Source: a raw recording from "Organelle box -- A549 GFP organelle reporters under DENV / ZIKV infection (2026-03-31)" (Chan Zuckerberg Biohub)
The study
Live A549 human lung adenocarcinoma cells, each well carrying one GFP-tagged organelle marker, were imaged in 3D every 6 h on a spinning-disk confocal, in two uninfected control wells or after adding Dengue or Zika virus.

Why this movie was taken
It is one field of many in a systematic collection pairing organelle markers with label-free images; it was not chosen for what it shows. This field is from the Zika virus well D5, one of nine filmed there with this marker; fields of one well may overlap and are not independent replicates. Left panel: GFP-tagged CLTA, a marker for clathrin-coated vesicles, as a maximum projection that may not span the whole cell depth, gamma 0.7, brightest parts can saturate. Right panel: the same field in label-free phase, one plane, reconstructed from brightfield. No channel reports which cells are infected. There are only 4 frames, at 0, 6, 12 and 18 h after the first; filming began a few hours after virus addition, exact delay and dose not given. Scale 0.352 µm per pixel. Cells can move, divide or detach unseen between frames. Contrast is fixed; bleaching, drift and focus are not corrected.

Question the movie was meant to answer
Do the distribution and brightness of the CLTA signal, and the cells' shape, number and arrangement, change over 18 h in a Zika-exposed well, or stay the same?

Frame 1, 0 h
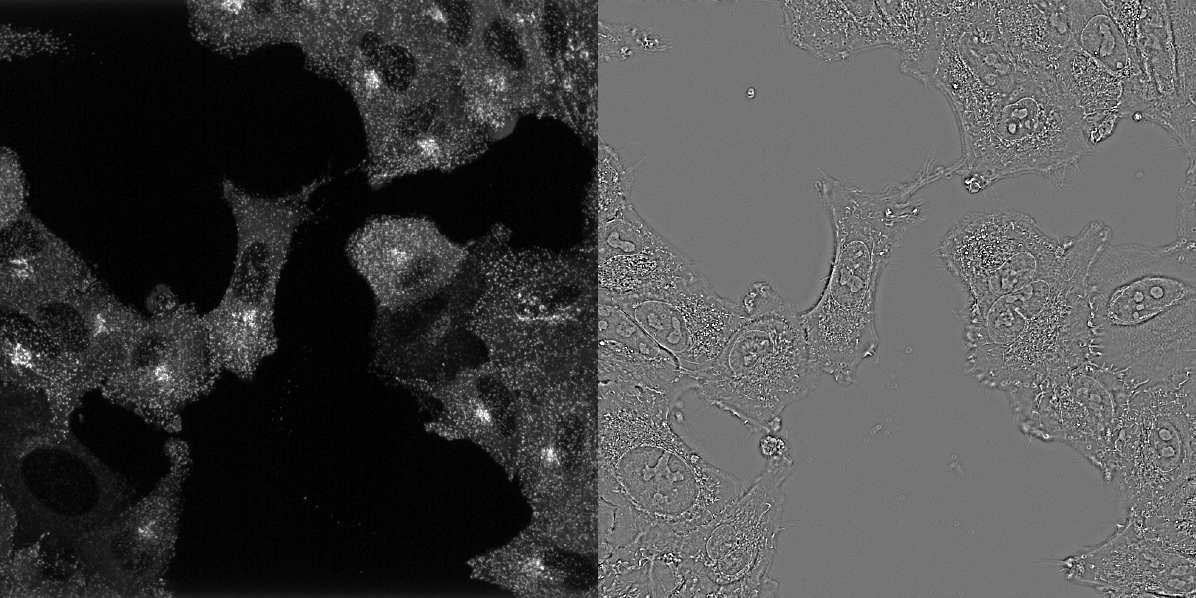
These A549 cells are running their clathrin system in what looks like its ordinary layout. Clathrin light chain A (CLTA) binds the heavy chains that form coats, which bud vesicles from the plasma membrane for endocytosis and from the trans-Golgi network and endosomes for sorting. GFP-CLTA accordingly marks hundreds of scattered puncta per cell, probably mostly coated pits and vesicles, plus a dense cluster beside many nuclei, probably the trans-Golgi and nearby endosomes. Unassembled CLTA likely makes the cytosolic haze, and nuclei stand out as darker ovals; puncta over them probably lie above or below in the projection.

In other work, Zika enters cells largely by clathrin-mediated endocytosis, then replicates on remodelled ER, so later infection could disturb trafficking or kill cells. Filming began hours after virus addition, so some entry may already have occurred, but nothing here identifies infected cells.

The cells are spread and adherent, in islands separated by bare substrate, with clear nuclei and nucleoli and no widespread rounding. One elongated cell touches the left island and extends thin processes toward the upper one. Sparse puncta on the open substrate may be membrane left by migrating cells. CLTA level already varies: a large cell at lower left is dim with few puncta, possibly from uneven tag expression.

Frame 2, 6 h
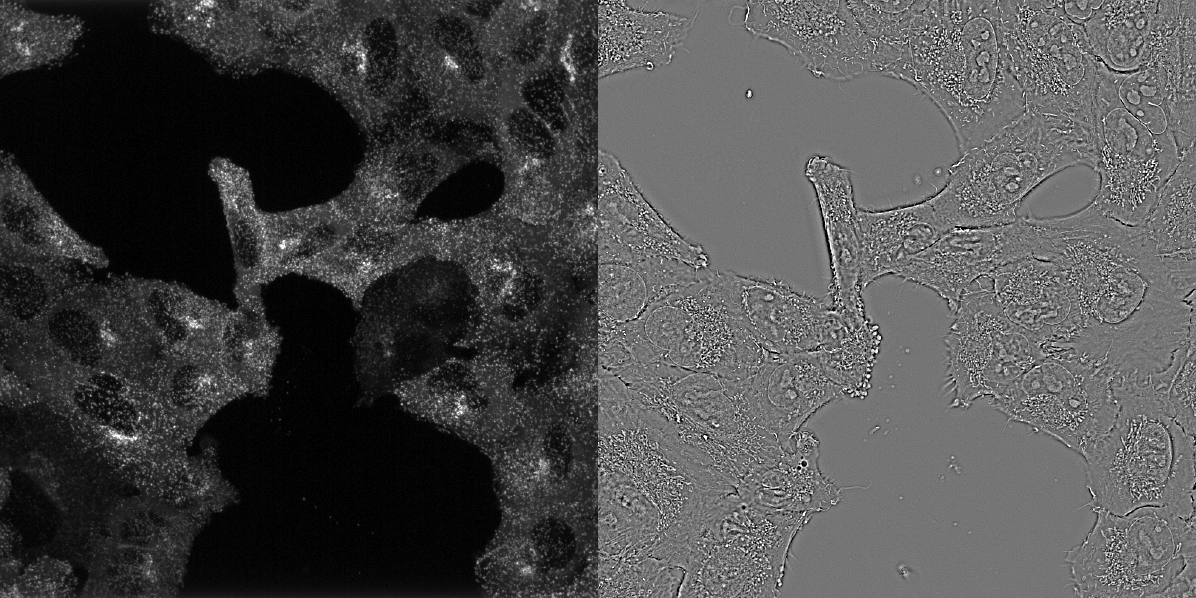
The A549 cells have spent these six hours closing the gaps between islands, which points to active migration and spreading rather than loss of adhesion: bare substrate falls from about 21,000 to 15,000 µm². A bridge of CLTA-positive cells now joins the upper, left and right islands and encloses a small bare patch, and the slit in the left island has filled. Two nuclei lie side by side in the bridge, one small and round, the other longer, with a cell border between them; they are perhaps daughters of an unseen division or simply two migrants. The bright cell at the tip of the right island has left its place, possibly into the bridge, leaving dim cells there.

The clathrin system keeps its layout, with scattered puncta and juxtanuclear clusters. The brightest clusters are about 15% less intense, but clusters in uninfected control fields fade as much over the same hours, so bleaching, flattening or focus suffices and a viral effect need not be invoked. Sparse puncta on bare substrate stay put, supporting the idea of adherent membrane residue.

A row of small blebs edges the tip of the left island, but control cells show beaded edges too. Nuclei look intact and rounding is not widespread, so no obvious Zika cytopathic effect appears, though infection itself remains unreported.

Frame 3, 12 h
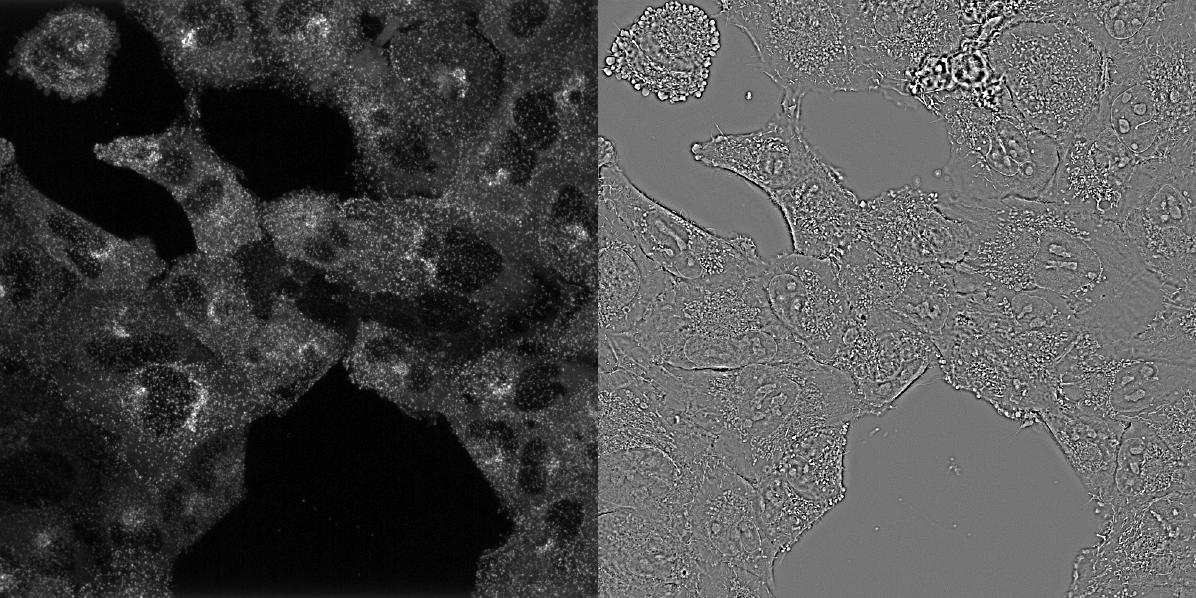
The A549 sheet keeps closing by migration and spreading, leaving about 10,000 µm² bare, but some cells now show distress. The left and right islands have met across the middle, and the small enclosed patch has filled. Very dim CLTA cells occupy part of the new junction, probably including the dim cell that sat at the right island's edge. The bridge cells have swung toward the left and now reach the upper island through a thin process.

One isolated cell at the upper left is a disc with a blebbed border. Blebs form when actomyosin contraction detaches membrane from the cortex, as in early apoptosis, but also around division or respreading. It retains punctate CLTA. A refractile clump on the upper island matches faint, smooth CLTA without puncta of its own, probably a dying cell or its remains. Either could reflect Zika injury or background death.

Beyond these, label-free contrast shows attached cells becoming more coarsely granular, a rise not seen over these hours in three uninfected control fields. Packed vesicles, vacuoles or lipid droplets could cause it; Zika elsewhere produces ER-derived vacuoles (PMC6971992), but no marker identifies them here.

Puncta and juxtanuclear clusters persist; one lower-left cell has CLTA curved along its nucleus, perhaps Golgi wrapping it. Clathrin's basic layout is therefore retained.

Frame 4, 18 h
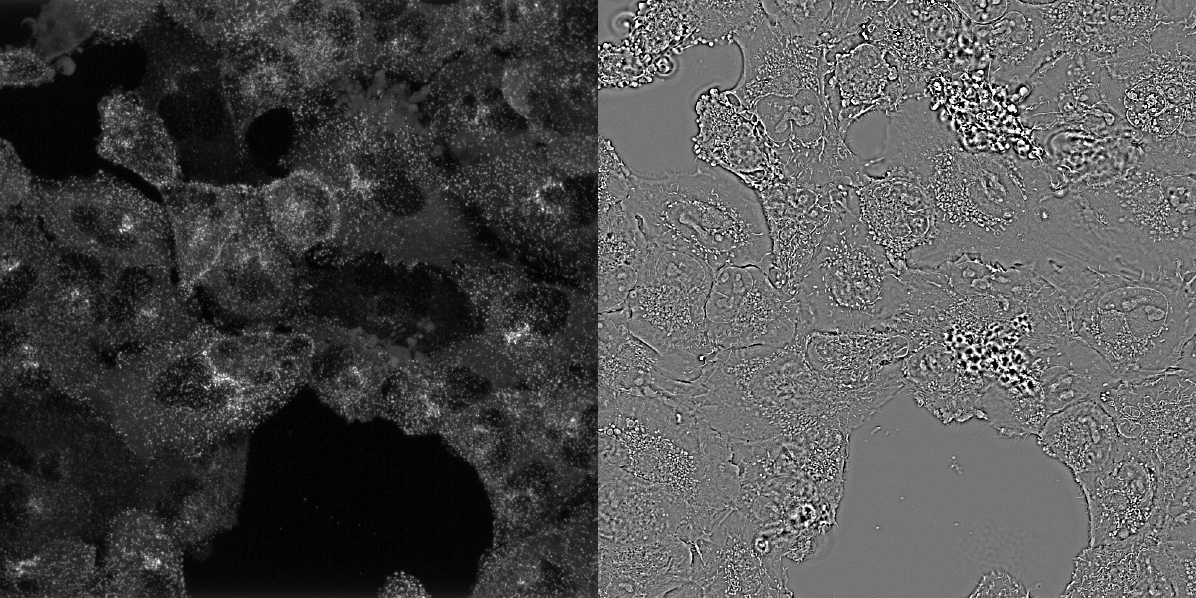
Cell injury is now spreading through the A549 sheet while surviving cells keep closing its gaps, with bare substrate down to about 6,900 µm². At the upper left, the isolated disc has given way to a granular body with smooth, punctum-free CLTA and round blebs, beside a blebbed cell that still holds puncta. Death is likely there, though which one the disc became went unseen. The clump on the upper island has enlarged, an out-of-focus mass lies beside it, and another clump overlies the central junction. The upper and central clumps match faint, smooth CLTA blobs, probably corpses or blebs holding unassembled protein, or autofluorescence. Refractile bodies also sit beside the lower gap.

A very dim, sparsely punctate cell has spread across most of the upper gap, leaving a small round hole. Several bridge cells have become compact, granular and beaded at their edges, with CLTA brighter at the margins, perhaps because thicker edges stack more membrane in projection. The large lower gap narrows slightly but persists.

Attached cells retain puncta, but strongly concentrated juxtanuclear clusters are fewer, while looser ones remain about as common, so trans-Golgi or endosomal clathrin may be dispersing. Control fields change less and show no comparable clumps at this time. Zika cytopathic effect would fit, although infection is unreported and interferon-competent A549 cells resisted death at low dose in other work (PMC7349056).

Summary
In these A549 cells, clathrin builds coated pits and vesicles at the plasma membrane and on trans-Golgi and endosomal membranes. CLTA therefore marks scattered puncta and, beside many nuclei, a dense cluster. At 0 h the cells form spread islands separated by bare substrate. By 6 h migration and spreading have built a bridge between islands, and juxtanuclear clusters are dimmer, as in uninfected fields. By 12 h the left and right islands have joined across the middle, attached cells look more granular in label-free contrast, one isolated cell is a blebbed disc that still holds puncta, and a refractile clump sits on the upper island. By 18 h a very dim cell has covered most of the upper gap, while the large lower gap persists. Clumps now lie at the upper left, on the upper island, over the central junction and beside the lower gap, probably dying cells or remains, and several bridge cells are compact and beaded. Puncta persist, but strongly concentrated clusters are fewer. The system thus combines continuing sheet closure with growing granularity, late death and a modest loosening of juxtanuclear clathrin.

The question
Arrangement clearly changes: islands merge at 6 and 12 h, and bare area falls from about 21,000 to 6,900 µm² over 18 h. Uninfected fields also close their gaps, so closure is not a Zika effect. Shape changes in a minority, with blebbing at 12 h and compact, beaded cells and clumps at 18 h. Cytoplasmic granularity rises more widely: strongly textured area goes from 22% to 39% of the attached-cell area, against 22–25% in three control fields at 18 h. CLTA puncta and typical cell brightness are broadly stable. The brightest clusters dim by about 30%; controls lose 24–29%, so much of that is probably bleaching or flattening. Strongly concentrated clusters, however, fall by about a third here and by more in two other fields of this well, against little change in controls (−16% to +8%). Cell number is unresolved, because cells enter, leave and overlap, and divisions go unseen. Granularity, clumps and cluster loosening are therefore associated with the Zika-exposed well, but this is one well, its fields are not independent, and infected cells are unmarked.

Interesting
1. Two clumps at 18 h overlie a largely continuous sheet and match faint, smooth CLTA without puncta. Dying cells may have been extruded while neighbours closed beneath them, or debris may have landed there. Similar clumps appear in two other fields of this well; of three control fields, one shows a granular patch at 12 h that is gone by 18 h. Death is likely, extrusion uncertain. Test with minute-scale 3D imaging, caspase and membrane-integrity dyes, and viral antigen staining.

2. Attached cells grow more granular from 12 h while their juxtanuclear clathrin loosens by 18 h. Zika can fill cells with ER-derived vacuoles before paraptosis-like death (PMC6971992), and crowded vacuoles might displace the Golgi; lipid droplets, lysosomes or cell thickening are alternatives. Test with ER, trans-Golgi and lipid-droplet markers alongside viral antigen, in replicate wells.

3. A few CLTA puncta on bare substrate in the lower gap keep their place through 18 h. Clathrin-rich adhesions exist, and retraction fibres can break off as footprints (PMC10920918), so these could be adhesive clathrin or membrane left by migrating cells, or fluorescent debris. Persistence is clear, identity is not. Test with membrane dye, integrin and heavy-chain staining, and an untagged control.

